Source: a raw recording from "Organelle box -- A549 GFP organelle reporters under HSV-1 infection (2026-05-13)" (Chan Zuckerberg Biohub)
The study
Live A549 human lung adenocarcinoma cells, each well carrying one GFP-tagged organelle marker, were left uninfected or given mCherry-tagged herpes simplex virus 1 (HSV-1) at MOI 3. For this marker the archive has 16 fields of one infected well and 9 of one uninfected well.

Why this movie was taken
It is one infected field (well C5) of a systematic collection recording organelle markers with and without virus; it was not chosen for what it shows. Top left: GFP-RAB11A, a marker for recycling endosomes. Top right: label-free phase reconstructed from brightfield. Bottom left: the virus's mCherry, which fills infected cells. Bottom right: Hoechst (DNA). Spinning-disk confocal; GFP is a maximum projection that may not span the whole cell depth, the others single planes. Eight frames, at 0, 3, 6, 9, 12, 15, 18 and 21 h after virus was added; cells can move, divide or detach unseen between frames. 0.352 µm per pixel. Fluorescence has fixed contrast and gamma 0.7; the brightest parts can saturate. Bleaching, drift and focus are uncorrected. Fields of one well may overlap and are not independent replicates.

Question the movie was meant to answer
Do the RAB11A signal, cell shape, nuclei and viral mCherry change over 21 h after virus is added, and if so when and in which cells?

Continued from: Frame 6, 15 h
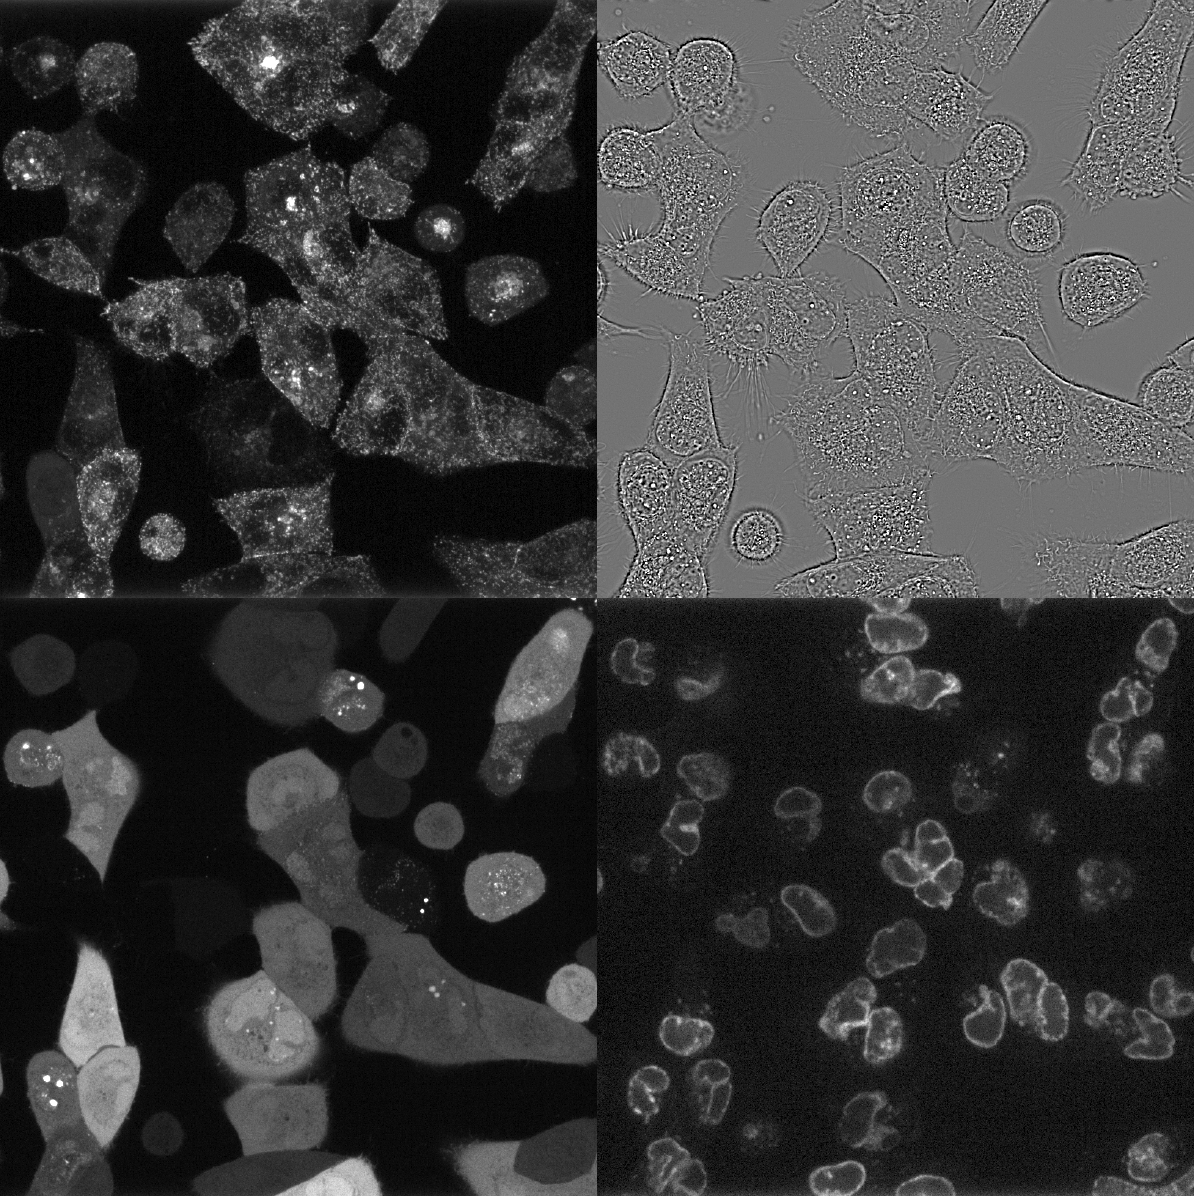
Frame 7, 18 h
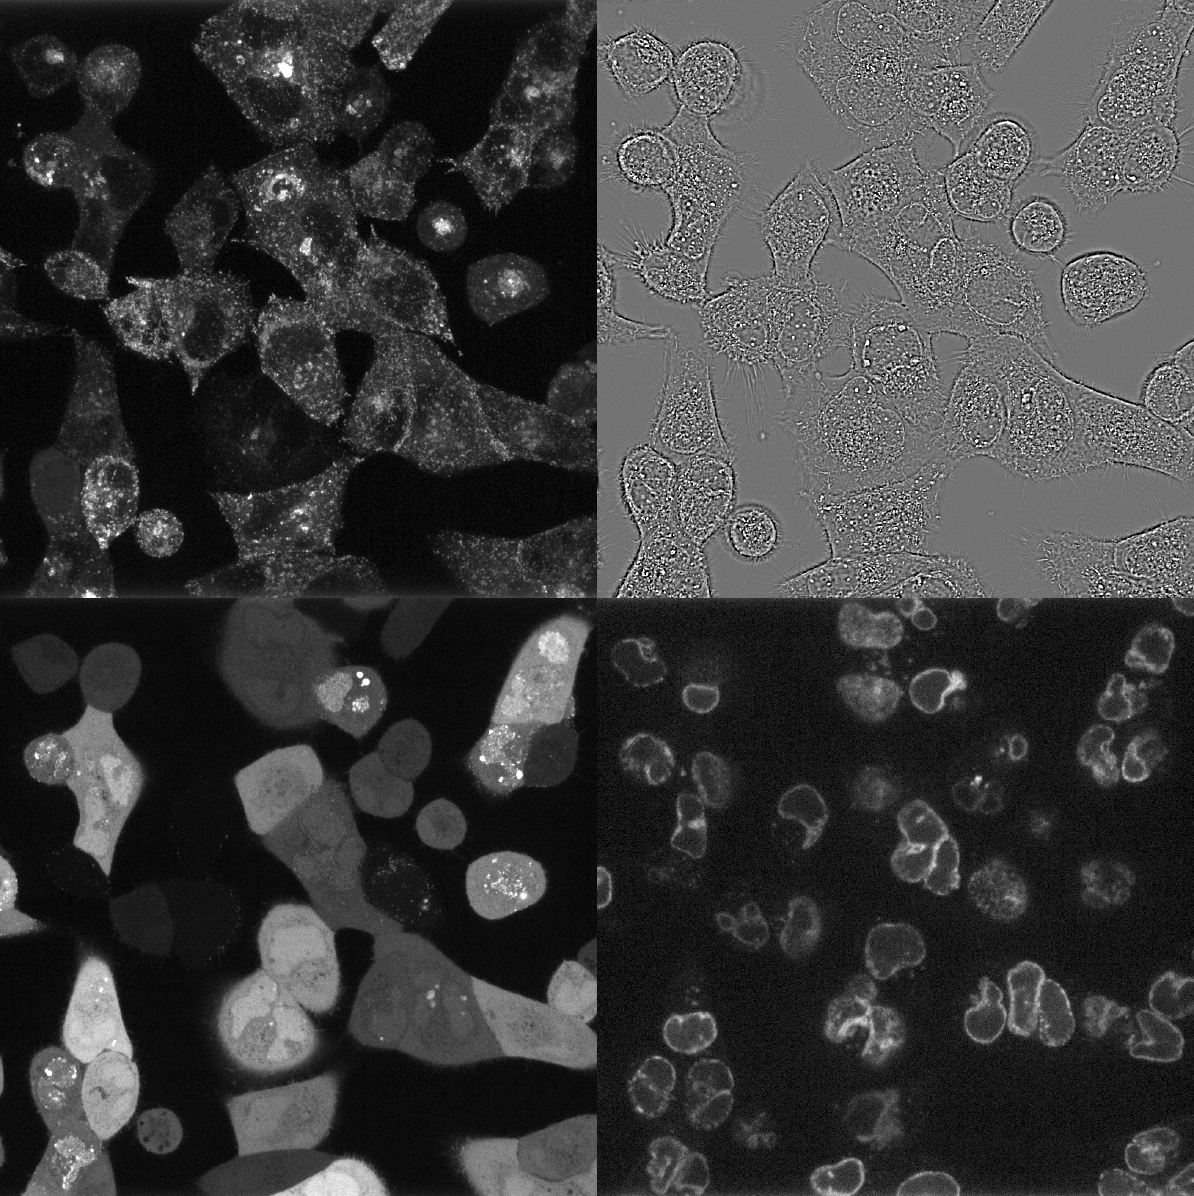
Infection is still deepening unevenly, with mCherry accumulating inside more nuclei. In the spindle-shaped cell and the small cell beside the large upper one, mCherry now fills sharply bounded, nucleus-like areas brighter than the cytoplasm, and Hoechst there is mostly a thin rim. This supports nuclear import or retention of tagged protein in remodelled nuclei. Of two neighbouring spread cells left of centre, one is only now becoming clearly positive, while the other, just detectable since 12 h, has barely risen. Late entry or delayed expression is still feeding the spread in stages.

At the lower right, the outer cell has more than doubled its mCherry and stands out sharply again, so it was catching up on its own rather than fusing. The middle, left and elongated upper cells instead remain matched to within about 15%, at almost the same level as at 15 h, and could still share cytoplasm.

In the central grainy cell, chromatin was marginated at 9 to 15 h and the nucleus is now a large, round, speckled disc. Grains lie around the nuclear edge over weak but real diffuse mCherry, which suggests an unusual or slow infection more than uptake of material from neighbours.

RAB11A forms a ring-like juxtanuclear cluster in the bright upper central cell and stays compact in the oval right-hand cell, suggesting clustered recycling membranes without establishing a role in envelopment.

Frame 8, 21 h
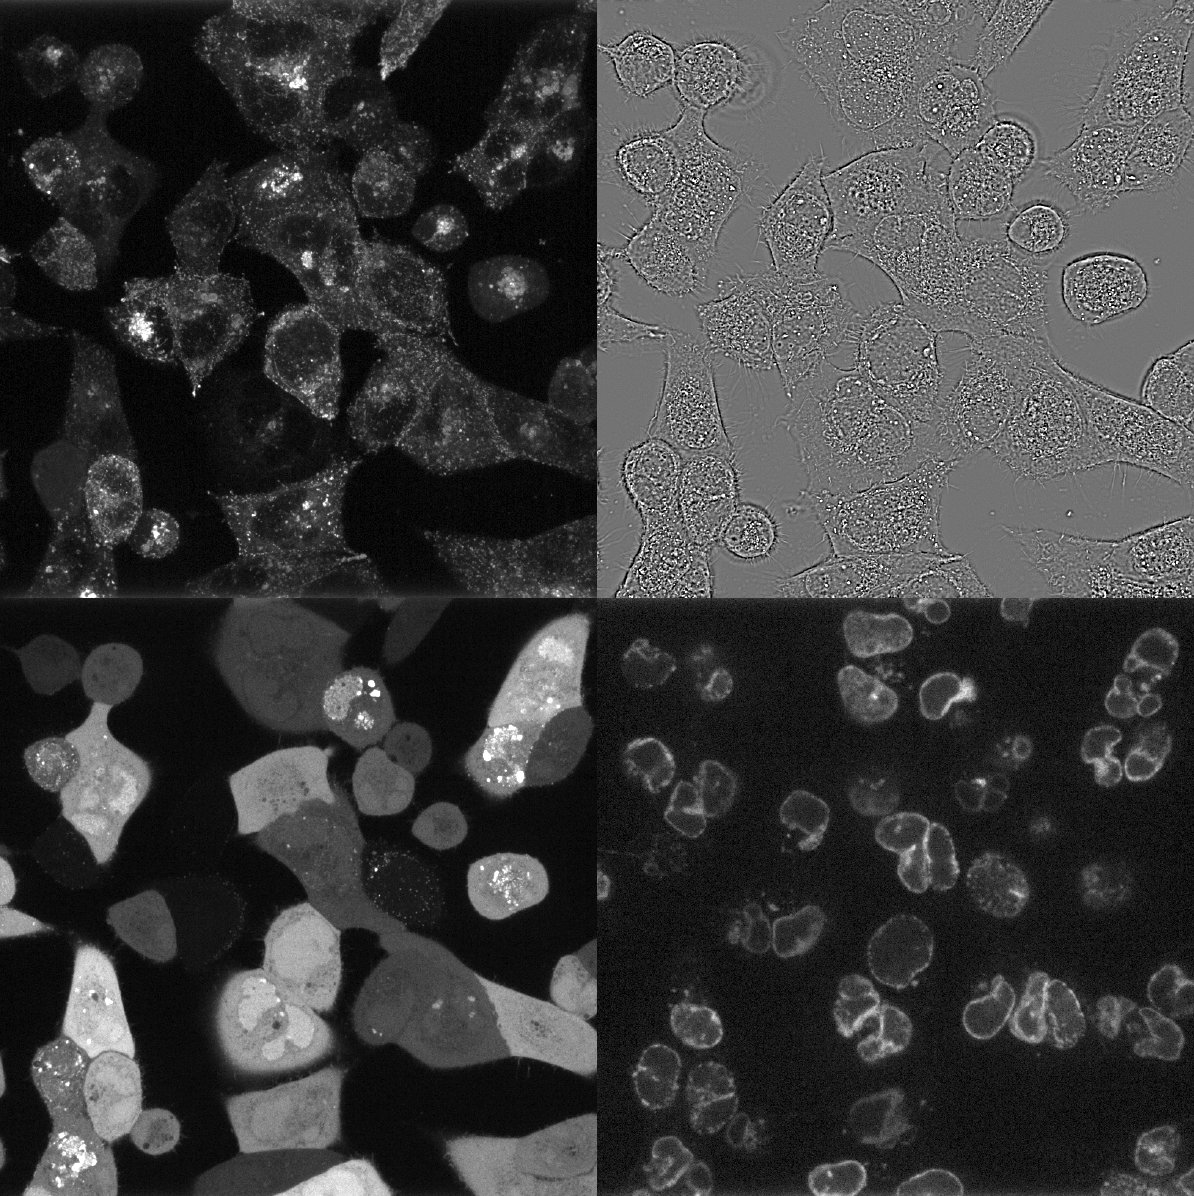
Infection is still advancing unevenly at 21 h, and late starters are now moving into strong expression. In the left-of-centre pair, one cell has gone from faint to clearly mCherry-positive while its neighbour stays almost flat at a faint level. The brightening cell has also gathered scattered GFP-RAB11A into a large bright cluster, perhaps because viral remodelling of microtubules or trafficking pulls recycling membranes together. One cell cannot show cause, but such clumps are now common here and rare in uninfected fields.

The spindle-shaped cell's nucleus is now a large, round, thin Hoechst rim filled with mCherry. Its section has grown from about 200 µm² at 9 h to nearly 500 µm², consistent with further replication-compartment growth. In the low-GFP cell, the mCherry-filled nuclear areas are more sharply bounded. Bright spots have grown or multiplied in several late-stage cells, fitting continued assembly or aggregation.

The grainy cell still shows little diffuse mCherry, and its grains now lie at the nuclear edge and in the cytoplasm. The middle, left and elongated upper cells at the lower right stay level while other bright cells keep rising, which strengthens the case for shared cytoplasm. Bright cells retain mCherry and mostly stay attached, so widespread lysis has not begun. The upper-left cell that rounded almost dark at 15 h has stayed round and become clearly mCherry-positive, so rounding came before strong expression there.

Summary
RAB11A-positive recycling endosomes return membrane and receptors to the surface, while HSV-1 expresses genes and replicates DNA in the nucleus, then assembles particles. At 0 h the A549 cells formed spread islands with juxtanuclear RAB11A clusters and peripheral puncta. Cells began rounding by 3 h, when only one compact cell carried mCherry, barely above background. Viral protein was faint in about eleven cells at 6 h, present in about two dozen at 9 h, and rose steeply by 12 h. It then spread unevenly to 21 h, probably through differences in genome dose, entry or cell state. Some nuclei became Hoechst rims with dim centres, hinted at 6 h and clear in several by 9 h, consistent with replication compartments displacing chromatin. RAB11A condensed in two rounded cells at 9 h, seemed more dispersed in others, then formed large clusters in several cells from 12 to 21 h. Most bright cells stayed attached, without widespread lysis.

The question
Largely yes. mCherry clearly changes: absent at 0 h, almost absent at 3 h, faint at 6 h, strong in many cells from 12 h, yet still very faint in a few at 21 h. Nuclei change clearly from 9 h, especially in the low-GFP cell, and by 21 h in the spindle-shaped cell, whose nuclear section more than doubles. Cells retract: covered area falls from 90% at 0 and 3 h to 67% at 9 h and 62% at 12 h, then levels off. Shape tracks mCherry level poorly at any one time, since bright cells stay spread, but rounded dim cells often brightened later. RAB11A rearranges in some mCherry-positive cells at 9 to 21 h, but not uniformly. In uninfected fields the cells kept filling their gaps, some divided, nuclei kept textured chromatin and mCherry stayed at background, so the retraction from 6 h and the chromatin rims go with infection. GFP dims there too (about 30% in three fields, against 45% here), so bleaching probably explains part of the dimming. There is one well per condition, so well effects remain, and the rounding at 3 h is not securely viral.

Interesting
1. RAB11A clusters as infection proceeds. Large bright clumps rise from about a dozen at 0 h to over 70 at 21 h, with a similar rise in a second infected field, but stay at about 15 or fewer in three uninfected fields. The very bright left-hand cell lacks an obvious cluster, so clustering may belong to a particular stage. In fibroblasts HSV-1 gathers early endosomes beside the nucleus and later disperses them (PMC7948757). Confidence in clustering is good, in stage dependence low. Frequent imaging aligned to each cell's mCherry onset, with microtubule and capsid labels, would test it.

2. mCherry becomes concentrated in nuclear areas, in the low-GFP cell slightly at 9 h and sharply by 12 h, and in the spindle-shaped cell by 18 h. One central cell instead has grains over a marginated nucleus at 9 h, at the nuclear edge and in the cytoplasm later, with very low diffuse signal. Tagged protein may be retained near replication compartments, and the grainy cell may be a slow or restricted infection, though uptake of neighbours' material is not excluded. ICP8 staining, photobleaching recovery and lysosome labelling would help.

3. Three touching cells at the lower right, including the elongated one above, differ about twofold in mCherry at 12 h, match by 18 h and then stay level while most other bright cells keep rising. Fusion or an open bridge would explain this, but RAB11A still lines the border between two of them. Confidence is moderate. A membrane label, or photobleaching one cell and watching the others, would decide.

